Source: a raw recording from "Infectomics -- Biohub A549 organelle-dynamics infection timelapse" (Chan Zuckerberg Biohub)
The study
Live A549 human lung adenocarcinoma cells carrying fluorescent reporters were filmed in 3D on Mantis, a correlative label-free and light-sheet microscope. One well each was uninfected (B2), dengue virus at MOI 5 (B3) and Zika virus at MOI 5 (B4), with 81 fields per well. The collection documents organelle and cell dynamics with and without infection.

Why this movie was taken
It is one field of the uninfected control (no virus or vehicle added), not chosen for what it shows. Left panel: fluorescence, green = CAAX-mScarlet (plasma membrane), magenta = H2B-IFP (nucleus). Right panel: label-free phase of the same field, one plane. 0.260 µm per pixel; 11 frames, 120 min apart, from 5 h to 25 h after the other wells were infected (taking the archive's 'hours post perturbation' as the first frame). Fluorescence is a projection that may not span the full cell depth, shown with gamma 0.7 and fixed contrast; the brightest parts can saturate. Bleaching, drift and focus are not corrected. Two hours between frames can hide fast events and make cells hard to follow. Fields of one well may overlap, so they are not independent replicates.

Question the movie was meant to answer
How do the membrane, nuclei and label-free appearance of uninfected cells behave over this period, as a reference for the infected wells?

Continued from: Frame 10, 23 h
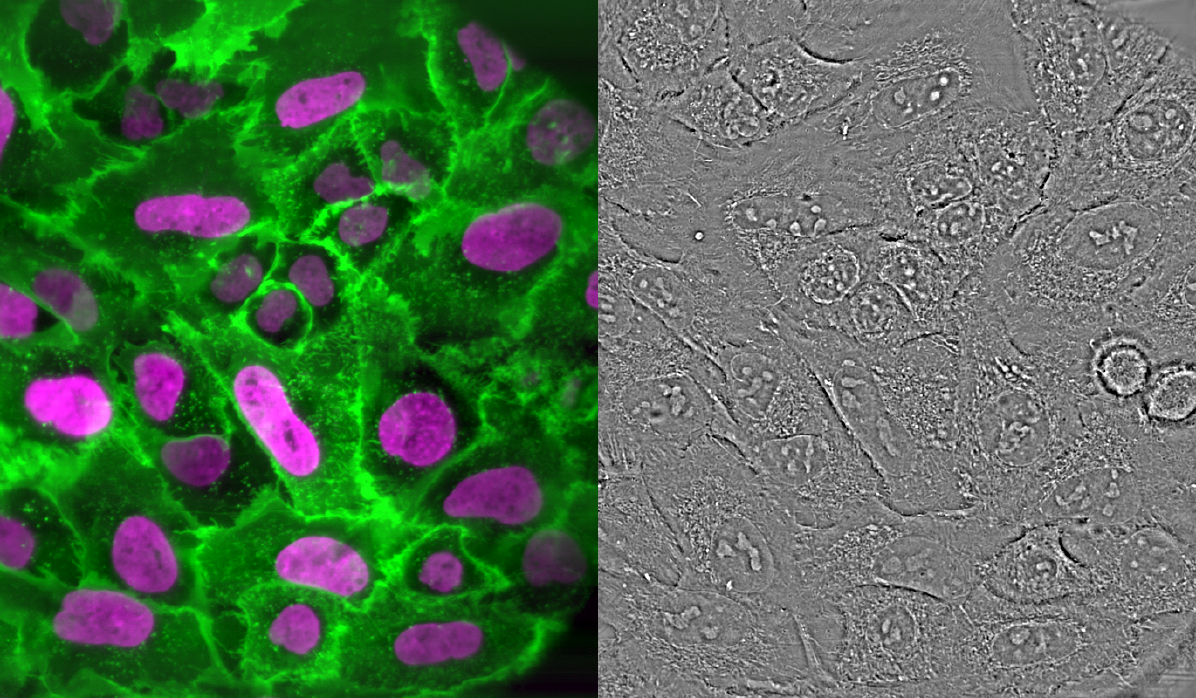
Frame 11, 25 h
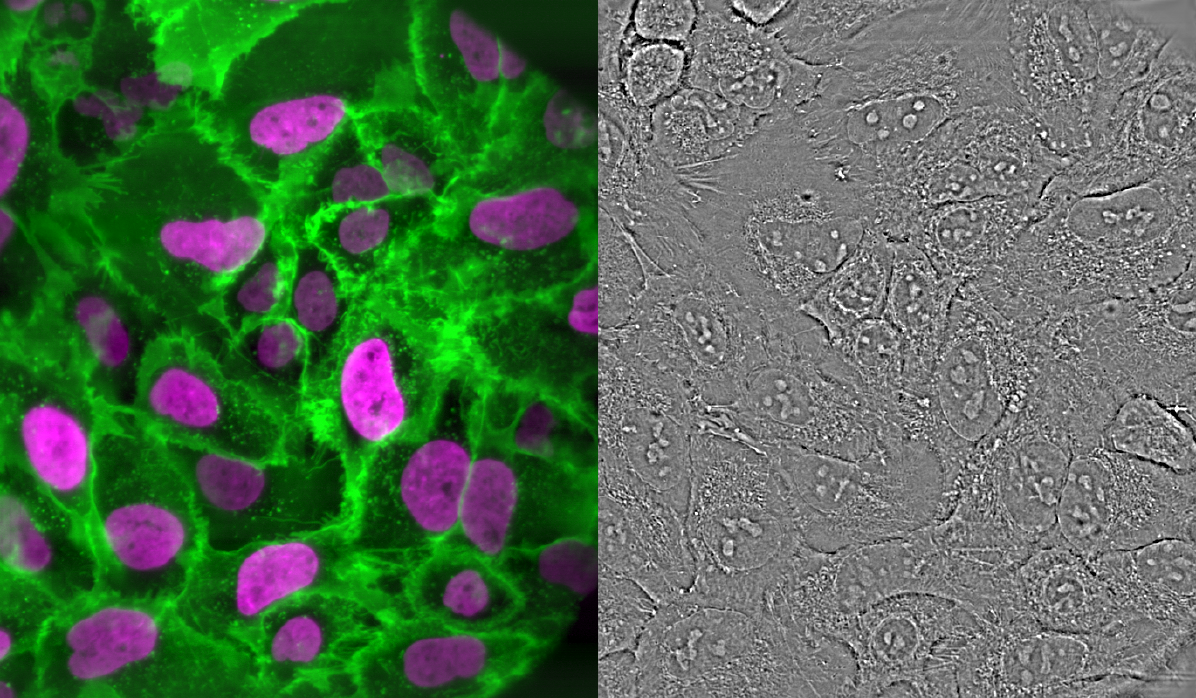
The sheet is rearranging by active crawling while division continues. The cell with the bright, elongated central nucleus has moved up and right, and its nucleus has shortened from about 34 to 27 µm and become slightly concave beside a field of CAAX puncta, again suggesting reversible deformation. Its lower-left neighbour has spread a low-CAAX lamella into the vacated territory, so movement leaves little bare substrate. To the right, two large interphase nuclei now face each other across a thin membrane. Both probably came from cells already there, so a close pair need not be sisters, which weakens the earlier sister readings.

The telophase cells at right have begun to respread: an angular, flattening cell holds a dim, lobed nucleus with about half the H2B of the nucleus seen there at 21 h, as expected for one daughter; its sister is not clearly traced. At upper left, two touching cells are newly rounded with strong phase edges. One holds a compact, curved chromatin bar and the other two small masses, which fits cells in or just out of mitosis, although the second is cut by the frame and could be abnormal. The trio persists, while the formerly two-lobed nucleus above it is indented again. As a baseline, uninfected cells divide, crawl and reshape nuclei without clear death.

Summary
These uninfected A549 cells form a nearly confluent epithelial sheet that keeps dividing while its cells crawl and change neighbours. CAAX-mScarlet follows their membranes and H2B-IFP their chromatin. Three mitoses were caught: a late prophase at 11 h with two interphase nuclei by 13 h, a prometaphase in a low-CAAX cell at 17 h that was probably complete by 19 h, and a late prometaphase or metaphase at 19 h with two nucleolated daughters by 21 h. A fourth, very probable, showed paired chromatin bars under two refractile spheres at 23 h, and newly rounded cells with compact chromatin at 25 h probably mark a fifth. Other divisions are inferred from small rounded cells that respread (5 to 7 h, 9 to 11 h) or from new nuclei (17 h, 23 h). Nuclei in view rose from about 28 to about 37, partly by migration. Spreading lamellae covered most gaps between 5 and 13 h; one that reopened by 21 h was covered by 23 h. Nuclei notched, bent and partly recovered as cells moved. Two compact central pairs stayed together while neighbours moved past, and one member of each divided late (19 to 21 h, 21 to 23 h). No clear death was seen.

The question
The movie answers this partly. Membranes kept continuous borders, ruffles and fine projections (5, 15, 25 h). Nuclei mostly remained in interphase, with mitoses at 11, 17, 19 and 23 h and reversible shape changes. Phase showed nucleoli and granular cytoplasm throughout, nucleolar loss in the mitotic cells at 11 and 17 h, and refractile rounding around division (5, 9, 23, 25 h). Rounding, indented or blebbed nuclei, CAAX puncta and a coarsely granular cell that probably was dividing (21 h) therefore occur without virus and are not by themselves signs of infection. One field cannot give division or death rates, and two-hour gaps hide mitotic timing. Mean nuclear H2B fell by about 30% from 5 to 9 h and only slowly afterwards, as early losses also did in two other fields of this well, so bleaching or imaging is likelier than chromatin loss. Infected wells were not seen here.

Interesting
1. The central pairs stayed compact for 20 h, with small nuclei and tall shared borders, and only one member of each divided. Their H2B began at a typical level but faded more than in many neighbours, perhaps from lower expression or because taller cells lift nuclei out of the projection. They could be a more cohesive, less motile state with diverging cycles. Persistence is clear; sisterhood and the state are guesses. Lineage tracking with a FUCCI reporter and E-cadherin staining would test this.

2. The left daughter of the 11 h cell had a nucleus that was lobed at 13 h, two-lobed at 17 and 21 h, nearly smooth at 23 h and indented again at 25 h. Recurring mechanical strain on a weak lamina is possible, as is imperfect reassembly after mitosis. The shape change is fairly certain, its cause is not. Lamin A/C imaging, actomyosin inhibition and faster 3D imaging could separate them.

3. CAAX puncta clustered beside the bright, elongated nucleus at 17 h, before it bent (19 h), stayed as it straightened (21 h), and lay beside its concave side at 25 h. They coincide with phase granules and glow faintly in far red, so they are probably endosomes or lysosomes near the centrosome. They may mark cell polarity, but their presence beside straight and bent nuclei alike means they need not cause the bend. The association is moderately sure, from one cell. LAMP1, Rab, Golgi and centrosome markers, with nocodazole, would test it.

